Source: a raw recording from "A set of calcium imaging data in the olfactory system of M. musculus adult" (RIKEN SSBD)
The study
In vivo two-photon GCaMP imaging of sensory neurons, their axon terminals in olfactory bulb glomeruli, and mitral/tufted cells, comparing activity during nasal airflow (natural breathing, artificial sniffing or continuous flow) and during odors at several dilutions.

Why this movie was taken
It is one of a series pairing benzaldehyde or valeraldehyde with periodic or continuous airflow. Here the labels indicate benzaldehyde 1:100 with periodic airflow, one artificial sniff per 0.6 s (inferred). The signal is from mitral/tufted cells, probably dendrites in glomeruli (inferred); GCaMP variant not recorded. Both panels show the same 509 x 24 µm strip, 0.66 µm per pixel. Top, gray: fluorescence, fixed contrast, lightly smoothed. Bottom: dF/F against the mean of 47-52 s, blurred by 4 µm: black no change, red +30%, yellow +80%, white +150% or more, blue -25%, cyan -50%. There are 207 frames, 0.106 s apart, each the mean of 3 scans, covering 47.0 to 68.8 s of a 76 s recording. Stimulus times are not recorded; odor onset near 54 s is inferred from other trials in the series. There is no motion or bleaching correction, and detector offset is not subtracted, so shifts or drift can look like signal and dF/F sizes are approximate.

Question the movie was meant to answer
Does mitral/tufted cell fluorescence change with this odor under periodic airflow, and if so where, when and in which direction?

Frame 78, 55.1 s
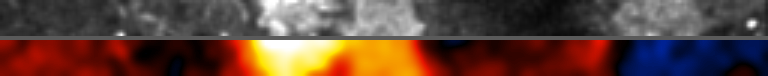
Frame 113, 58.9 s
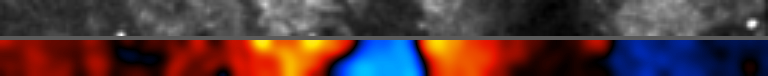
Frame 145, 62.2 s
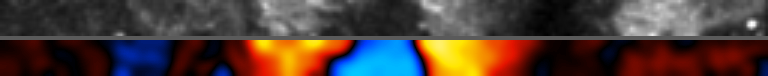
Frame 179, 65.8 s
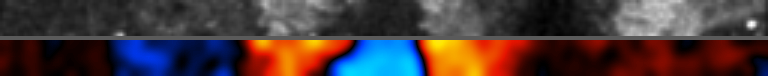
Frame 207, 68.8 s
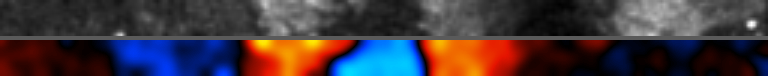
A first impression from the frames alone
Middle glomerulus flips from strong excitation to a flat, long-lasting silence. Seen: the tuft rises early to about 60% near 55.0 s, crosses its average near 55.9 s, falls below its former sniff troughs and stays near -40% with almost no rhythm until the end, long after the probable odor end at 61.0 s. In raw fluorescence it changes from a bright tuft to a dark band while its neighbours brighten. Inference: sensory neurons with high affinity may enter depolarization block or adapt, or local GABA may overtake the early drive. The notes cite other work in which suppressed tuft calcium nearly always came with reduced glutamate, favoring lost input. Loss of airflow responses along with odor responses points to an input or output of this glomerulus being disabled, rather than a simple return to baseline.

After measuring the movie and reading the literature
Strong benzaldehyde switches one smell-relay unit off
In both trials with strong benzaldehyde, one relay unit in a mouse's smell centre answered the first sniff, then lost nearly all its sniff rhythm and stayed well below its resting level until the excerpt ended about 8 seconds after the odor appeared to stop; the cause was not tested, though failing input from the nose is most likely.

What failed in this glomerulus is untested: there is no image of sensory terminals or glutamate, no dilution series, no drug and no recovery period. What the pixels show is clear in 2 of 2 benzaldehyde movies and 0 of 4 valeraldehyde movies, in what is probably one glomerulus of one mouse.

Before odor the middle tuft brightens at each artificial sniff. It peaks on the first benzaldehyde sniff, then falls smoothly. Later sniffs, which still lift the mid-left and right glomeruli, lift it by almost nothing. It passes below its deepest earlier trough at 56.73 s and ends at 0.29 and 0.27 of its earlier mean. Its sniff rhythm falls to 2-3% during odor and about 1% or less afterwards; an added 5% rhythm would have been detected. The odor seems to end at about 61.2 s, when the right glomerulus regains larger sniffs. The excerpt stops at 68.8 s of 76 s, so recovery within the trial is unknown.

Processing could not easily have made this. Averaging three scans to 0.106 s leaves a 0.6 s rhythm visible elsewhere in the same strip. Movement is at most 0.35 µm and no middle pixel is clipped. Display levels differ between movies, so I compare only within each one.

The likeliest cause, at about 60%, is failing sensory input, possibly depolarization block. The nearest paper opened, PMC11633753, shows the same shape at strong odor in mitral/tufted tufts and in sensory terminals, and blocking GABA-B and D2 receptors did not remove it. Another found suppressed mitral/tufted calcium nearly always with reduced glutamate.

Several measurements pull the other way. The fall takes 2.12 s to reach 10%, against 0.74 s after valeraldehyde. A small rhythm survives during odor. The mid-right area also loses most of its rhythm while staying bright, and the right glomerulus is reduced only during odor. Two neighbors remain strongly excited throughout. Inhibition inside the bulb, which another group favors for sensitive glomeruli, therefore stays a real rival at about 28%.

The first reader described the event correctly and was right that it is no plain return to baseline. Which listed cause applies cannot be settled here. The source paper was not found; the file label suggests Figure 8 or S8 may plot it. This is a new case of a known kind; what is left as new is the near-loss of the airflow rhythm from the second odor sniff on.

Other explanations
1. Inhibition within the bulb, from this glomerulus or its strongly excited neighbors: about 28% as main cause. For: mid-left stays at about 1.8 and mid-right at about 2.3-2.4 times their pre-odor level to the end; the right glomerulus is reduced during odor; the valeraldehyde dip shows suppression after excitation; PMC11908152 explains high-concentration loss by inhibition (opened in passages). Against: near-total loss of sniff drive for about 12 s; PMC8059884 found suppressed mitral/tufted calcium nearly always with reduced glutamate (opened in passages). Not excluded by any measurement here.

2. Sensory adaptation or receptor-level inhibition without block: about 9%. For: also removes input. Against adaptation: PMC11633753 argues that a drop below baseline during odor is hard to get that way. These movies cannot separate it from block.

3. Block of the mitral/tufted cells themselves: about 2%. Against: sustained depolarization should hold dendritic calcium up (inference).

4. Motion, focus, bleaching or display clipping: about 1%. Against: shifts of at most 0.35 µm, registration unchanged, bright spot at 0.97, no clipped middle pixels, repeat in 106.

5. Blocked nose or stopped airflow: excluded as sole cause, since the right glomerulus stays sniff-locked.

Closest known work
NEAREST, opened: PMC11633753, Sci Adv 2024 (passages and one long section). Same: mitral/tufted GCaMP in mouse glomeruli; strong odor gives a brief response, then below baseline, with a late rebound; traced to sensory neurons and modelled as depolarization block. Differs: ethyl tiglate and hexyl acetate, urethane, with terminal imaging, drugs and concentrations. Left as new here: the odor (benzaldehyde), near-loss of the airflow rhythm, and failure from the second sniff on, in one glomerulus. I saw no sniff-locked analysis in the passages read, but did not read every page.

PMC8059884 (opened in passages): suppressed mitral/tufted calcium nearly always with reduced glutamate. Supports lost input; no lasting one-sniff switch seen there.

PMC11908152 (opened in passages): sensitive glomeruli lose response at high concentration, explained by bulb inhibition. Supports the rival.

PMC13116878 (opened in passages): resting glomerular calcium depends on spiking, sensory neurons and airflow. Background for reading a level below rest.

PMC4585128 (not opened, search abstract): habituation after 30 s of odor reflects reduced peripheral input. Similar site; different, slower protocol.

PMC13066794 (not opened, search abstract): responses that persist after odor.

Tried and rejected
- Comparing floors between movies: withdrawn. The bright spot before odor is 0.273 in 107 and 0.204 in 106, the same condition, so levels are not comparable across movies. Within-movie ratios are used instead.
- 'Complete' loss of rhythm: narrowed, because 2-3% remains during odor. Its phase differs from mid-left by 1.67 and 2.29 rad (pre-odor -0.2), so it is not simple bleed from mid-left; a small true residue is possible.
- Abrupt, simultaneous stop of drive: rejected (2.12 s against 0.74 s).
- Hidden rhythm through clipping to black: rejected, no clipped middle pixels.
- Registration: no change.
- Offset fits of the middle tuft in periodic valeraldehyde: set aside, later sniffs contaminate them.
- Search by spike-decrement wording: mostly insect work, not used.

